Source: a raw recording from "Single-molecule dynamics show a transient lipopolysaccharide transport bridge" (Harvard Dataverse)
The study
The authues film single dye-labelled subunits (LptA, B, C, D or E) of the machine that carries LPS from the inner to the outer membrane, in bacteria inferred to be live Escherichia coli, under several inductions and controls.

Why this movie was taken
It is one of several recordings collected to compare cells with an arabinose-inducible LptC-LptA fusion, induced or uninduced. This one is induced (concentration unknown; strain inferred as LT116). Yellow to white: labelled LptB, the cytoplasmic ATPase of the inner-membrane complex, by TIRF, which lights only the cell side next to the coverslip. Blue: cell bodies from one inverted phase-contrast still taken about 19 s earlier and repeated in every frame, so it cannot show change and may be offset. One panel, 30.7 µm square, 0.080 µm per pixel; 150 frames 0.10 s apart, 0 to 15.2 s, the start of a 41 s recording. No stimulus during the movie. Lightly smoothed, background subtracted, fixed contrast; no bleach or drift correction. Spots may bleach, blink, leave the lit zone or be dye on glass. Brightness and counts are not comparable between movies.

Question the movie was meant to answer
How do single LptB molecules move, and for how long are they seen, when the LptC-LptA fusion is induced?

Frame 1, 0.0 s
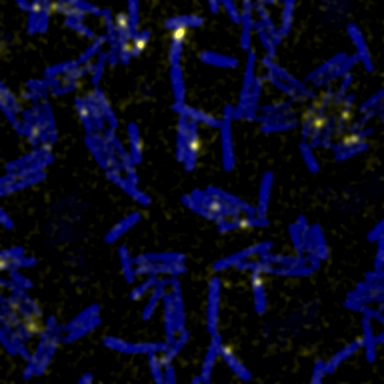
These rod-shaped *E. coli* must keep supplying LPS to their outer membrane. In the Lpt machine as known from other work, a pair of LptB ATPases sits on the cytoplasmic face of LptFG and burns ATP to extract LPS from the inner membrane. LptC passes it to LptA, whose linked folds span the periplasm to LptDE in the outer membrane. LptB never touches that bridge, but its motion can report on it: a complex free in the inner membrane should diffuse, one bridged to the nearly immobile LptDE should stay put, and unbound cytoplasmic LptB should usually move too fast to form a compact spot. The experiment asks how LptB behaves when LptC and LptA are made as one induced chain, which could favour bridging or disturb normal assembly.

At the start, detectable LptB is sparse: a couple of dozen spots are scattered over singles and packed microcolonies, and most cells show none, as expected if few copies are labelled or lit near the coverslip. Several compact spots, as in the central cluster, fit slow or membrane-bound LptB, while fainter haze could be moving or out-of-focus molecules. The brightest, where two cells meet, may hold several dyes. One frame cannot separate tethered from diffusing molecules, or from dye on glass.

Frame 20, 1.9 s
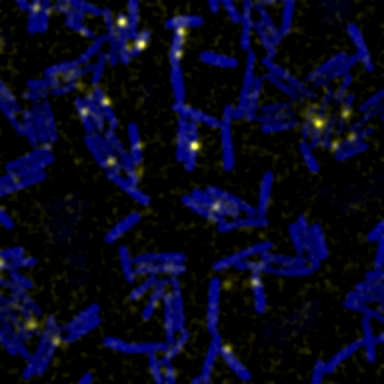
Part of the visible LptB population is confined rather than roaming the inner membrane. Spots in the paired cells at centre-top, in the right-hand cluster and at several other sites hold position to within roughly 0.1–0.2 µm for 1.9 s, whereas a membrane complex diffusing at, say, 0.1 µm²/s would wander nearly 1 µm. Bridging to LptDE is a good candidate, but slow unbridged complexes or dye stuck to glass could look similar.

Other LptB signals turn over. One spot is caught only around 0.3 s, in the cell column at upper right, while another appears at 0.6 s in the left microcolony and then stays nearly still, perhaps captured there or recovering from a blink. The very bright junction spot drops sharply between 1.0 and 1.3 s, consistent with several dyes losing some by bleaching or departure; a second spot was already visible below it before that drop. The central cluster's LptB brightens at 1.0–1.3 s, then dims in place, so brightness changes need not mean unbinding.

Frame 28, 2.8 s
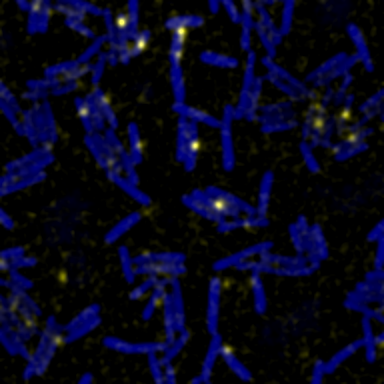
Confined LptB persists while individual signals switch on and off around it. Spots in the paired cells at centre-top, in the cell below the T-shaped junction and in the right-hand cluster have stayed nearly in place since the start, now 2.8 s, which strengthens the case for immobile complexes but still does not separate bridging from stuck dye.

In the central cluster, LptB brightens again between 1.9 and 2.0 s and then holds steady, within about 0.2–0.3 µm of its dimmer position. That fits a dye recovering from a dark state, or a second labelled LptB arriving close by.

LptB in the long microcolony at left-centre fades abruptly between 1.9 and 2.0 s without moving away, so bleaching or release is likelier than slow diffusion. In the small fan of cells at lower centre, a spot sharpens at 2.0 s and weakens by 2.4 s, perhaps brief membrane binding or a blink. A new spot at 2.8 s lies outside any cell, so some signals are probably free dye or debris.

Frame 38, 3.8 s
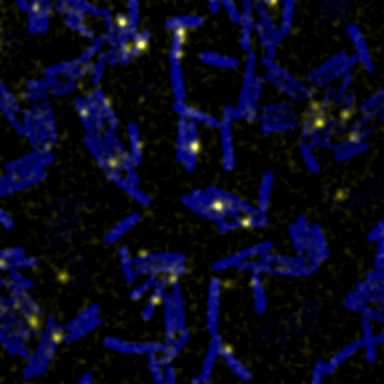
LptB signals keep appearing at fixed sites while the long-lived confined ones persist. A bright spot switches on at 3.3 s at the lower edge of the central cluster and barely moves through 3.8 s. In the lower-centre group, one spot on the bundle's upper edge rises at 3.1 s, stays bright until 3.6 s and dims in place by 3.8 s, while another emerges at the bundle's lower corner around 3.5–3.6 s. No visible track leads into these sites, so LptB was probably captured from a fast, blurred pool or its dye left a dark state; slow membrane diffusion into place is less likely.

LptB in the small fan sharpens again at 3.0 s, within about 0.3 µm of its dimmed position, which favours blinking over unbinding.

The cell-free spot seen at 2.8 s is still there a second later, and another appears at 3.8 s. Glass-stuck dye can therefore mimic confinement, so stillness alone does not demonstrate bridging to LptDE.

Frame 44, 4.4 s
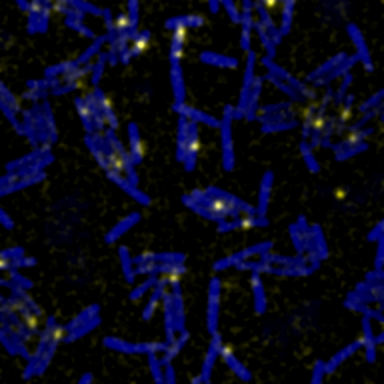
Dye photophysics alone can end an LptB signal on this timescale. A cell-free spot in the gap left of the lower-centre bundle stays put through 4.2 s and is gone at 4.3 s, although it has no cell to diffuse through, so it bleached, went dark or came off the glass. A visible lifetime is therefore not a bridge lifetime.

LptB signals in cells vanish similarly. The spot on the bundle's upper edge remained clear until 4.1 s, so the dimming noted at 3.8 s was only a fluctuation; it is lost by 4.3 s. The small fan's LptB weakens nearly in place over the same period, while the bundle's lower-corner signal almost disappears around 4.0–4.1 s and returns at the same site, as a blink would.

In the left-centre microcolony, LptB flares at 3.9 s, then continues dimmer about 0.3–0.4 µm away, either one complex hopping or, perhaps likelier, one of two neighbours going dark. Both central-cluster spots remain confined.

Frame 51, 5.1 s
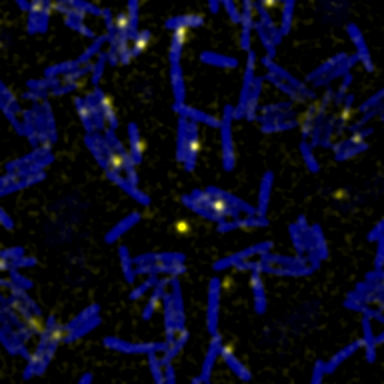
Shorter-lived LptB signals end during this interval while the most confined ones persist, so the visible population still spans a wide range of durations. The lower of the LptB signals below the T-junction, in place since about 0.8 s, is lost between 4.4 and 4.6 s without moving, after nearly 4 s of confinement. LptB at the lower edge of the central cluster, which switched on at 3.3 s, weakens in place from 4.5 s and is lost by about 5.0 s. The lower-centre bundle's corner signal fades between 4.6 and 4.9 s, and a bright LptB in the right-hand cluster, present since the start, goes abruptly between 4.9 and 5.1 s. None leaves a sideways track, so bleaching, a dark state or release into the fast pool fits better than slow membrane diffusion. The abrupt losses look like single dyes going out; the lower-edge and corner signals fade over several frames, hinting at rapid blinking, more than one dye or movement away from the coverslip.

LptB in the paired cells, at the T-junction itself and in the central cluster stays fixed. A cell-free spot brighter than any LptB in cells appears at 5.1 s, so dye sticking to glass continues.

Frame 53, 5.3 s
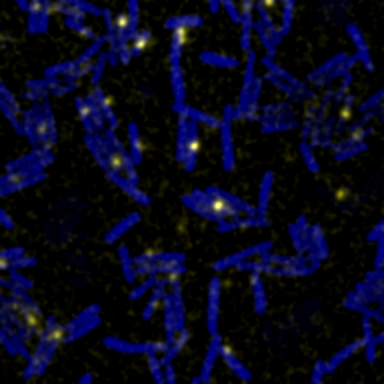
Within 0.2 s, the most confined LptB molecules do not move, while dye off the cells loses most of its light in one step. The very bright cell-free spot below the central cluster is still strong at 5.2 s and falls to about a quarter of that or less at 5.3 s, but a dim spot remains at the same place. That is what a small clump of dyes on the glass would do if most of its dyes went dark or came off together. Neither brightness nor a sudden stepwise loss therefore identifies a working Lpt complex.

LptB in the central cluster, the paired cells and the cell below the T-junction keeps its position, still compatible with bridging. In the lower-left microcolony, an elongated LptB signal resolves at 5.2 s into two spots roughly 1 µm apart, and mainly the upper one remains at 5.3 s. Membrane diffusion could produce this, but two neighbouring molecules, one going dark, fit equally well. Weak signals at 5.3 s near the lower-centre bundle's upper edge and lower corner lie close to earlier sites, hinting at blinking or rebinding, though one faint frame cannot establish either.

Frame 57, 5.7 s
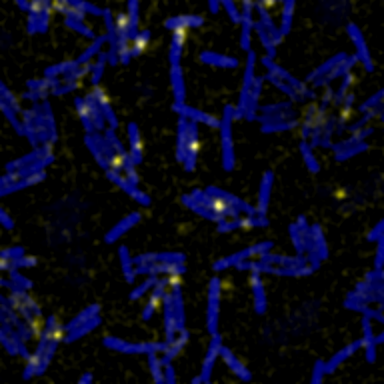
LptB signals recur at sites that had gone dim, while one molecule may be moving through the membrane. The weak lower-corner signal of the lower-centre bundle strengthens to a clear spot by 5.7 s, so the hint at 5.3 s was real there, whereas the upper-edge signal fades. LptB in the small fan sharpens again at 5.6–5.7 s, and another signal rises at the lower edge of the central cluster, close to the one lost by about 5.0 s. Repeated return to nearly the same places favours blinking or rebinding at a stable site.

In the lower-left microcolony, the upper LptB spot shifts about 0.5 µm in small steps over 0.4 s, then elongates. Slow membrane diffusion could produce this, though overlapping neighbours remain possible. In contrast, LptB in the left microcolony and on the small fork at bottom centre is lost within one frame, typical of bleaching or a dark state. The long-lived central and paired-cell LptB stay fixed.

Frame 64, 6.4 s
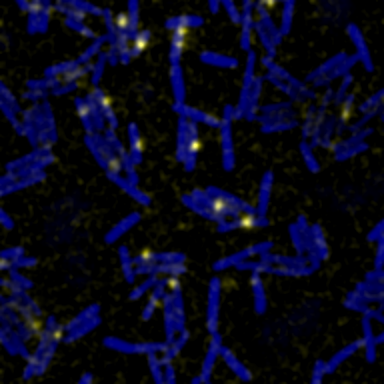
LptB signals are again starting and stopping at fixed sites rather than along visible tracks. At the lower edge of the central cluster, the signal that was returning at 5.7 s brightens in place from about 6.1 s, and LptB on the lower-centre bundle's upper edge appears abruptly at 6.4 s, close to an earlier site. Dye recovery or repeated capture at a stable location could explain both.

LptB in the small fan is nearly lost between 5.9 and 6.2 s, whereas the left-centre microcolony's LptB holds until 6.3 s and drops sharply at 6.4 s. A cell-free spot also vanishes in that last step, so bleaching or a dark state could account for these losses without release from the Lpt complex.

The possible mover in the lower-left microcolony now stays within about 0.1–0.2 µm, which weakens the case for free membrane diffusion; overlapping neighbours or a hop followed by capture fit better. LptB in the central cluster and the paired cells remains confined.

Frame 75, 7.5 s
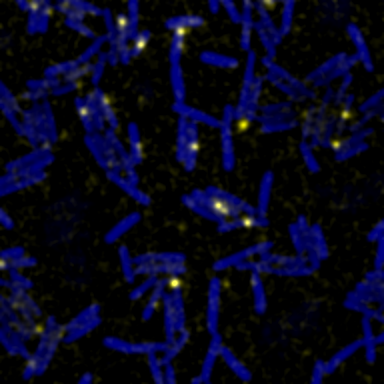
A second LptB molecule becomes visible beside the long-lived one in the central cluster, arriving or leaving a dark state. It is absent at 7.1 s, present at 7.3 s and still there at 7.5 s, about 0.6 µm away, while the original spot stays put; a single complex hopping cannot explain both. LptB at the cluster's lower edge also remains confined.

In the right-hand cluster, another LptB signal rises gradually at a fixed site from 6.6 s and is clear by 7.5 s, while the lower-centre bundle's corner LptB brightens by 6.8 s and holds. LptB on that bundle's upper edge, by contrast, is gone by 6.6 s, so its 6.4 s appearance was very brief. The lower of two LptB signals below the T-junction also fades without its neighbour moving.

Cell-free dye flashes at 6.6 and 7.3 s, and the bright signal just off a cell end at 7.5 s may be dye too, so brief appearances remain weak evidence for LptB capture.

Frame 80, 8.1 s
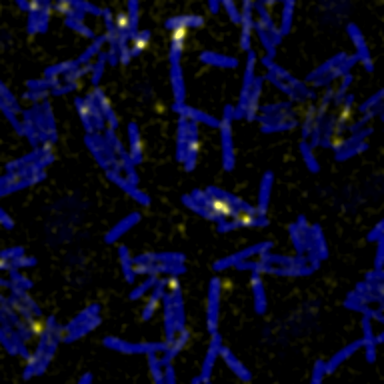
The LptB neighbour at the T-junction comes back, either leaving a long dark state or replaced at the same place. The signal there brightens abruptly at 7.8 s, elongates and stays bright through 8.1 s. Its centre shifts about 0.2 µm from the dimmer spot, so an added neighbour fits better than one complex moving. The bright, elongated signal has the same centre, shape and size as the one lost by 1.1 s, so a labelled site that was unseen for more than 6 s has most simply switched on again; recapture of another LptB at a stable docking site would look the same.

LptB at the central cluster's lower edge creeps about 0.2–0.3 µm between 7.8 and 8.1 s and dims at the end, while the cluster's other two LptB signals keep their positions. This suggests slow, restricted motion, though a shift near localisation error is weak evidence for release from a bridge.

On the lower-centre bundle's upper edge, LptB is visible from 7.7 to 8.0 s and then lost in place, another brief binding or blink. The lower-left microcolony's LptB brightens without travelling. The bright signal off a cell end is already gone at 7.7 s, consistent with transient dye.

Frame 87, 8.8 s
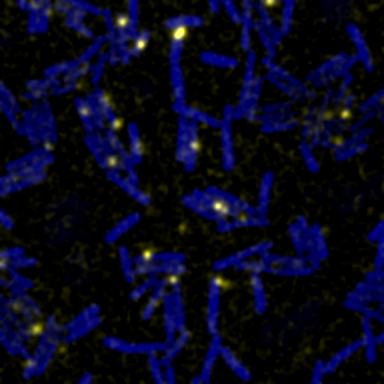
LptB turnover continues at compact sites, while the blurred signal of something moving fast shows up outside the cells. In the left-centre microcolony, the lower LptB sharpens from faint haze at 8.3–8.5 s to a clear spot by 8.8 s, at the place where LptB was last bright before 6.4 s. Return after about 2 s favours a blink or a stable docking site over chance capture. LptB on the colony's inner side, at a site empty until now, rises within two frames to a clear spot at 8.8 s, so capture from the fast pool or a first exit from the dark state are both open. At the upper inner edge, LptB is clear from 8.2 to 8.5 s and then fades in place.

LptB on the lower-centre bundle's upper edge reappears at 8.6 s and holds, adding to the repeated use of, or blinking at, that area. At the central cluster's lower edge, LptB drops sharply by 8.2 s, then stays dim within about 0.2 µm, which points to dye loss rather than escape by diffusion.

Cell-free signal near the T-bearing cell's lower end broadens at 8.2 s, shifts about 1 µm and is lost by 8.4 s, probably loose dye. LptB in the paired cells, central cluster and T-junction remains confined.

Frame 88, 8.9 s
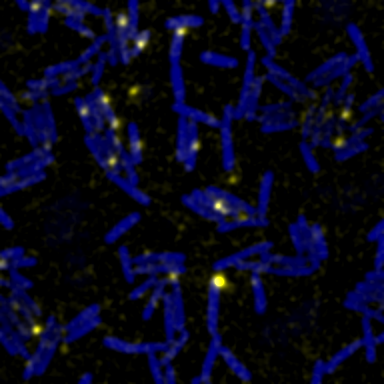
Within a single 0.1 s step, LptB signals are lost where they sit, which again points to dye going dark or abrupt release rather than slow membrane diffusion. Below the T-junction, the bright LptB signal drops sharply but a weaker spot remains within about 0.2 µm. This fits the neighbour that came back at 7.8 s switching off again while the other stays confined. LptB on the lower-centre bundle's upper edge almost disappears, ending another short appearance at that repeatedly used area.

In the left-centre microcolony, LptB at the upper inner edge brightens again at the site it lit until 8.5 s, and the inner-side and lower spots hold. A blink or rebinding at a stable site fits this return.

The spot that lit the upper end of the lower-centre cell at 8.8 s flares into the brightest signal in the field. Arriving loose dye or a multi-dye aggregate is likelier than one LptB; the faint signal just off that cell is separate and has been there since the start. Two new cell-free spots show that dye still reaches the glass. LptB in the central cluster and paired cells holds position.

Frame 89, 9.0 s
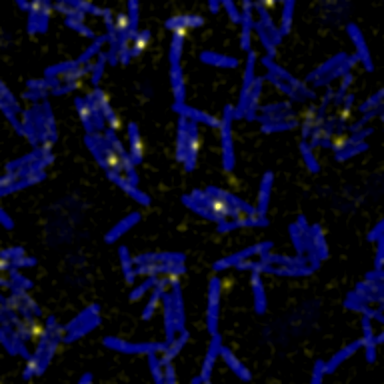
The brightest signal of the last frame behaves like loose dye or an aggregate rather than LptB held in a Lpt complex. Within 0.1 s the flare at the upper end of the lower-centre cell is gone completely, after two frames. The weak spot about 0.7 µm away, off the cell, is not the same particle displaced: it is a dim glass-bound neighbour that has kept its place since the start. Of the two new cell-free spots, one disappears at once and the other dims in place, so dye contacts with the glass vary in length too.

In the left-centre microcolony, LptB that had just brightened at the upper inner edge weakens in place, which makes lasting capture there less likely. LptB lower in the same colony brightens without moving. In the central cluster, the neighbour beside the long-lived LptB fades to a faint shoulder while the original stays fixed, as expected if one of two dyes bleached, blinked or left. LptB near a cell end at lower left, lit on and off within about 0.3 µm since 4.7 s, brightens again, another site that keeps or recaptures its molecule.

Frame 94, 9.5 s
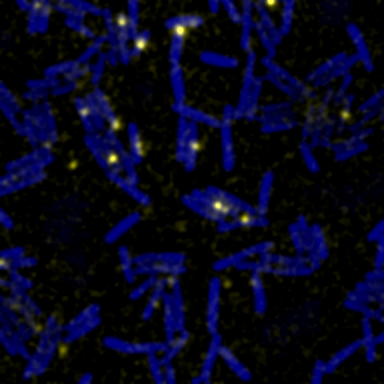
LptB signals recover in place within the central cluster while others are lost elsewhere, so visible occupancy keeps turning over at fixed sites. At the cluster's lower edge, LptB, dim since 8.2 s, is faint at 9.0 s, strengthens from about 9.4 s and is bright by 9.5 s. The neighbour beside the long-lived LptB is resolvable again at 9.5 s, so permanent bleaching is unlikely if it is the same molecule; a blink or rebinding fits better.

In the left-centre microcolony, LptB on the inner side dims by about half at 9.3 s and returns at the same site at 9.4 s, which favours a blink. In contrast, the lower LptB in the right-hand cluster declines over about 0.4 s without moving. The lower-left colony's LptB is lost by 9.2 s, then shows faintly at the same place from 9.4 s, and the recurring signal near the cell end there fades by about 9.3 s.

A cell-free spot from 9.1 s stays put through 9.5 s, and another beside the lower-left cells holds as well, so dye on glass again mimics confinement.

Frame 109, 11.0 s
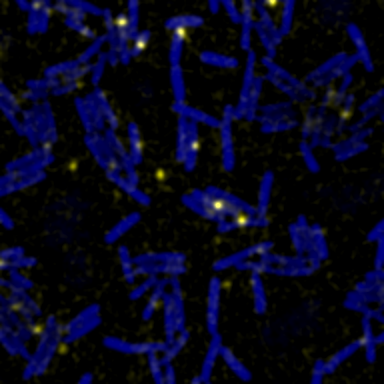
One of the longest-held LptB molecules goes out. In the left-centre microcolony, the LptB on the upper outer side has sat still since 0.0 s, with a spread no larger than that of dye on glass; it is steady at 10.8 s, weaker at 10.9 s and gone at 11.0 s without leaving a track. After 11 s at constant brightness, loss this abrupt fits one dye bleaching or entering a dark state, though release from the bridge into the fast pool would look the same.

Its neighbours flicker instead. The lower LptB dims at 9.8 s, flares back at 10.3 and 10.7 s at the same site, and is nearly dark by 10.9–11.0 s. LptB on the inner side is missing at 9.8–10.2 s, returns to the same site at 10.4 s and is gone again by 10.9 s, so both probably blink or rebind.

In the central cluster, the neighbour of the long-lived LptB is lost by 9.8 s, while the original dips at 10.2 s and recovers in place. LptB at the lower edge creeps only about 0.2–0.3 µm in 1.5 s, compatible with a restrained complex. LptB in the paired cells and below the T-junction also stays confined.

At upper right, a diffuse signal at a cell end at 10.0 s lies about 1 µm away, off the cells, by 10.2–10.4 s and is lost by 10.5 s: probably loose dye. A bright cell-free spot at 11.0 s shows that stray dye continues to land.

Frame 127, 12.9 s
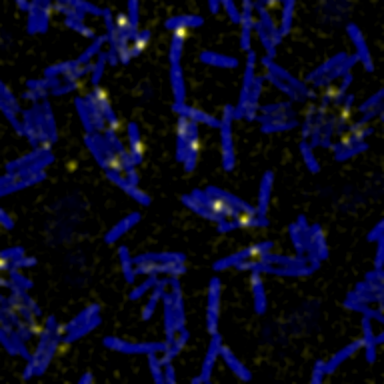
LptB signals that looked finished come back, so several earlier losses were not permanent. At the central cluster's lower edge, LptB dims by 11.3 s, is undetectable at 11.6 s and returns from 11.7–11.9 s within about 0.2 µm of its old site. In the left-centre microcolony, the lower LptB partly recovers at 11.1 s, goes dark and is bright again at 12.5 s within about 0.2 µm, and the inner-side LptB flashes again at 11.2 s and around 12 s at its own site. On the lower-centre bundle's upper edge, LptB lights again from about 11.7 to 12.4 s. Blinking explains all of these most simply, though rebinding remains possible. The colony's upper outer LptB, lost at 11.0 s, does not return.

That colony also gains LptB at its upper end, visible from 11.6 s and then confined, while LptB in the small adjacent cell stays put. In the right-hand cluster, more LptB becomes visible by 12.9 s beside the spot that persists.

A diffuse LptB patch appears at 12.9 s beside the fixed spot in the paired cells, possibly a mobile molecule blurred within the exposure. The cell-free spot of 11.0 s is gone by 11.1 s, as expected of transient dye, and the dim one off the lower-centre cell, present since the start, ends at about 12.0 s.

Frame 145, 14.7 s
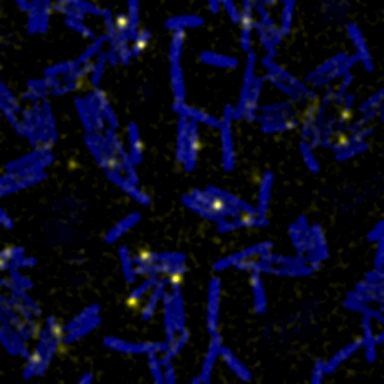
One LptB travels through the membrane in the paired cells, the clearest mobile molecule so far. The diffuse patch of 12.9 s becomes a blurred spot that advances in every frame along one cell of the pair, about 0.8 µm in 0.4 s, to the cell's end, and is gone by 13.4 s. That pace suits an inner-membrane protein diffusing at a few tenths of a µm² per second or a little less (0.3–0.5 µm²/s for a one-helix protein, PMC4276291), so this is what an unbridged LptB complex could look like. Within 2 µm of it, the long-lived LptB stays fixed throughout, a direct contrast between free-like and held behaviour.

The LptB confined below the T-junction since the start stops being visible: bright at 12.9 s, it falls to faint haze within 0.1–0.2 s and stays faint at 14.7 s. Loss in essentially one step and without a track fits bleaching or a long dark state of the last active dye, or release into the fast pool, so a bridge may have outlived its signal.

At 14.7 s, LptB shines again at the lower-centre bundle's upper edge and lower corner, after faint signal there at 14.1 and 14.4 s. Return to these used areas favours blinking or rebinding. The equally sudden spot at a nearby cell tip may be stray dye.

LptB in the central cluster holds position, while its lower-edge neighbour dims in place from 14.1 s. The left-centre colony's upper-end LptB lasts through 14.4 s, then disappears.

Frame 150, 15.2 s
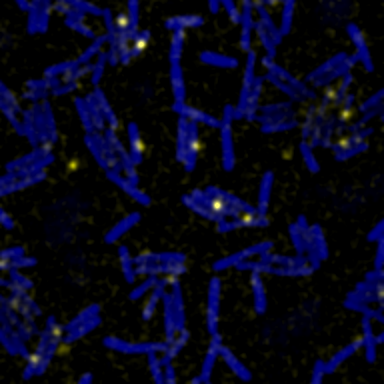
Visible LptB keeps turning over at fixed sites to the end, while a few molecules stay confined. At the lower-centre bundle's upper edge, LptB is bright through 14.8 s and almost gone at 14.9 s. The corner signal dims at 14.8 s, returns in place at 14.9 s, then fades by 15.2 s; a drop and recovery that brief favours blinking. The nearby cell-tip spot fades by 15.1 s, still possibly dye.

LptB at the central cluster's lower edge recovers by 15.0 s, so its earlier dimming was temporary. The left-centre colony's lower LptB is lost by 15.0 s without moving. LptB in the central cluster and paired cells stays put; below the T-junction, no clear spot has returned.

Over 15 s, visible LptB ranges from 0.1 s flashes to confinement throughout, with one convincing diffusive track, in the paired cells just before 13.4 s. This is compatible with the induced fusion supporting bridged complexes. However, a cell-free spot is still fixed at 15.2 s, and uninduced cells of a related strain in the same dataset also hold LptB still for 15 s, so confinement by itself is not evidence that induction created the bridges.

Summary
In *E. coli*, the LptB ATPase drives LPS out of the inner membrane; LptC and LptA pass it on toward LptDE. A complex joined to LptDE should move little, because outer-membrane proteins are immobile in other work (PMC11912417), whereas a free one should diffuse.

Here a sparse set of LptB signals stayed confined from 0.0 to 15.2 s, notably in the central cluster, the paired cells, the upper-left group and the right-hand cluster. Around them, LptB signals appeared and vanished in place, in 0.1 s to several seconds. The central cluster's lower-edge signal is present at 0.0 s, absent at 5.1 s and present again at 7.5, 9.5 and 15.2 s. A left-centre LptB steady since the start went out at 11.0 s, and the T-junction site lost its bright signal at 13.0 s; because two molecules were probably there, its 13 s occupancy need not be one molecule's lifetime. One LptB clearly travelled, about 0.8 µm along a cell in 0.4 s (12.9–13.3 s), beside a neighbour that stayed fixed. Cell-free spots also flashed or persisted, one from 9.1 to 15.2 s, so stillness and loss alone cannot reveal bridge formation or release.

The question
Partly answered. Most LptB signals that can be followed for a second or more are confined to about 0.1–0.2 µm; the steadiest spread only 0.05–0.09 µm, hardly more than dye on glass. Clear membrane travel was seen once, at a pace expected of an unbridged inner-membrane complex; the lower-left shift at 5.3–5.7 s stays ambiguous. Visible durations run from a single frame to the whole 15.2 s: the frames at 0.0, 5.1, 7.5, 9.5 and 15.2 s show the same sites occupied in the central cluster and paired cells. Those longest durations are minimum values for the sites, since identity across gaps is unproven and the clip ends first. Fast cytoplasmic LptB is largely invisible here. Confinement fits bridging with the induced fusion, but stuck dye, bleaching and blinking prevent a bridge lifetime. Two uninduced recordings from the same dataset, from a strain labelled LT17, also hold LptB signals in cells for about 15 s with similar spread, so confinement does not require induction. Whether the fusion changes its extent needs matched strains and lifetimes corrected for bleaching.

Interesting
1. LptB signals return to the same places: the central cluster's lower edge and the lower-centre bundle's upper edge repeatedly, and the T-junction's bright, elongated signal with the same centre and shape at 0.0–1.0 and 7.8–8.8 s. Stable docking sites could recapture LptB, but blinking is at least as likely. Recurrence is fairly sure, recapture is not. Fixed cells and a second dye would separate them.

2. LptB signals sometimes pair closely, about 0.6 µm apart in the central cluster at 7.5 and 9.5 s. This is far too wide for one LptB dimer, so two complexes may share a region of envelope; clusters of LptD are known (PMC11912417), but chance or neighbouring cells could explain it. Low confidence. Two-colour LptB–LptD imaging with membrane outlines, compared with randomised positions, would test it.

3. Lasting LptB signals concentrate in some groups, while many cells show almost none. Cell-to-cell variation in the timing of arabinose switch-on, known from the native operon (PMC3935871), might vary bridge number, but sparse labelling or TIRF contact may suffice. Low confidence. Measuring fusion level and LptB confinement in the same cells would test it.

